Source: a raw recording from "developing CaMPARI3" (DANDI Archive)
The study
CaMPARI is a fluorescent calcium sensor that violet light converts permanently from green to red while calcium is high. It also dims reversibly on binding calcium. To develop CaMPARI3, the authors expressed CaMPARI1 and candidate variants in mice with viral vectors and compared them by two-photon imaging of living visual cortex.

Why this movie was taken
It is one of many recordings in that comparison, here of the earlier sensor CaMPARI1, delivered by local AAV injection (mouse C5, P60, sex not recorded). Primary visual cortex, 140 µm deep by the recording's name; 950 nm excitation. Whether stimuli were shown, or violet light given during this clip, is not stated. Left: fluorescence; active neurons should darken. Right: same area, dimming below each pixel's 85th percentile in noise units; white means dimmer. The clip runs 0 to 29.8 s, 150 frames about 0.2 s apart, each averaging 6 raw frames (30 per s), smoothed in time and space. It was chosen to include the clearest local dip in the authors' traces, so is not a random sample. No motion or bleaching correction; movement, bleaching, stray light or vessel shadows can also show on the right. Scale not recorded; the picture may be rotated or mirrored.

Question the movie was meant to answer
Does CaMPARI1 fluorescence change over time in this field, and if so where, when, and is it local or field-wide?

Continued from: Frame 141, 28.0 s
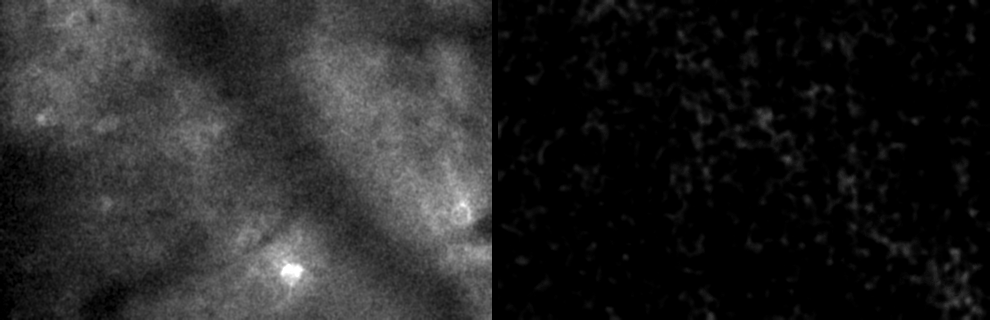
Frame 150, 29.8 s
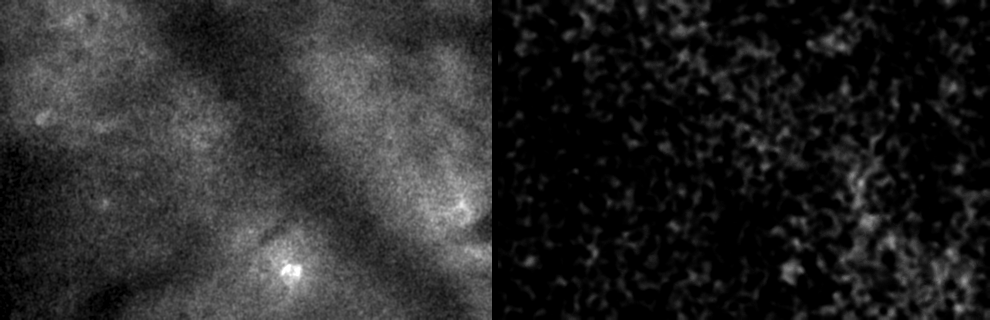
The labelled tissue reaches a bright state by 28.4 to 28.8 s, then starts a sixth dimming at about 29.0 s that is still strengthening when the clip ends, with the band already 4 to 15% down and the rest of the tissue about 3%. Scattered weak dimming gathers along the vessel band, with a streak inside it, a compact patch just below that and a broad lower end, the pattern of earlier episodes. The same vessel or its absorbing blood is probably involved, since no labelled cell is visible at the patch.

The brightest cell dims with the band from about 29.2 s, losing about a tenth of its light above its surroundings. A small calcium rise is possible, but its core becomes notched, so slight focal movement explains this at least as well. The right-edge cell keeps its ring. The upper right spot stays bright; the weak specks that lead this episode lie beside it, so they are not its return.

Across the clip, CaMPARI1 fluorescence changes repeatedly and reversibly, a few percent field-wide and most strongly along the vessel band. The right-edge cell's dip near 12 s and the left-hand spot's dips are the best calcium candidates, but none is established as firing.

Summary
Neurons in mouse visual cortex express CaMPARI1, which dims reversibly when calcium enters during firing and brightens as pumps and exchangers clear it. Much of the fluorescence is probably unresolved neuropil, crossed by a dark band that is probably the shadow of a vessel above: the same band follows the same course in a recording of this mouse named 20 µm deeper, and dims there too.

The tissue dimmed and recovered repeatedly, by about 5% across the field and about 20% along the band at the troughs. The first episode began near 1 s, was deepest from 2.4 to 5 s and had largely cleared by 8.8 s, with full brightness at 10 s. A sustained second dimming ran from about 10.4 to beyond 20 s, with troughs near 13.2 and 17.4 s and only partial relief between them. Weaker ones began near 23.4 and 25.5 s, and another was growing at 29.8 s. The band also measured up to about 14% wider when dim. A vessel or its absorbing blood is the likeliest cause.

The right-edge cell lost about half of its light above its surroundings between 10.4 and 12 s and recovered by about 16 s, keeping its ring shape. A left-hand spot lost about half near 5 and 13.6 s. The brightest cell lost about a fifth from 1.8 s and was nearly back by 5.6 s, but its core dimmed unevenly.

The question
Partly answered. CaMPARI1 fluorescence does change, reversibly. The change is both field-wide and regional: all tissue dims by a few percent, and the vessel band four to five times more (5.0, 13.0 and 17.4 s). The field is about as bright at 28.4 s as at 0.0 s, and brightest at 10 s, which argues against steady bleaching as the main cause.

Local dips also occur: the right-edge cell (10.8 to 16 s), a left-hand spot (5.0 and 13.6 s), the brightest cell (1.8 to 5.6 s) and a small upper right profile (0 to 3 s, 11.2 to 14 s, 22.0 to 22.8 s). The first two dim in the pattern of their own bright image, as clearly dipping cells do in other CaMPARI recordings of this set, while most other cells keep their contrast. That favours calcium, but none is established as firing, because slight depth shifts cannot be excluded and no stimulus or electrical record is available.

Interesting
1. Recurring vessel-band dimming, often clearing last at the lower end. This could be irregular vasomotion or changing blood absorption above the plane; blood vessels alter even calcium-insensitive GFP signals in mouse cortex (PMC12119086). I am fairly confident that it is not mainly neuronal firing, but unsure of the mechanism, because a shadow that deepens off centre also looks wider. Filling the plasma with a dye of another colour and measuring vessel diameter alongside a calcium-insensitive neuronal label would test it.

2. The right-edge cell's ring-shaped dip, which led the band's second dimming and recovered over about 4 s. Calcium in cytoplasm around a nucleus, with CaMPARI1's slow calcium release (PMC6202339), fits its shape and speed. Confidence is moderate: a fainter ring beside it also weakened, so a local tissue shift is possible. A calcium-insensitive label in the same cell, fast volume imaging, or simultaneous electrical recording would separate calcium from focus.

3. The brightest cell's core repeatedly turned notched and refilled, often as the field dimmed and recovered. This may report slight brain movement; the tissue also shifted sideways by about a pixel as it dimmed, perhaps with locomotion or blood volume. Display clipping of this very bright cell exaggerates the shape change, so confidence is low to moderate. Tracking depth while recording breathing and running would test this.

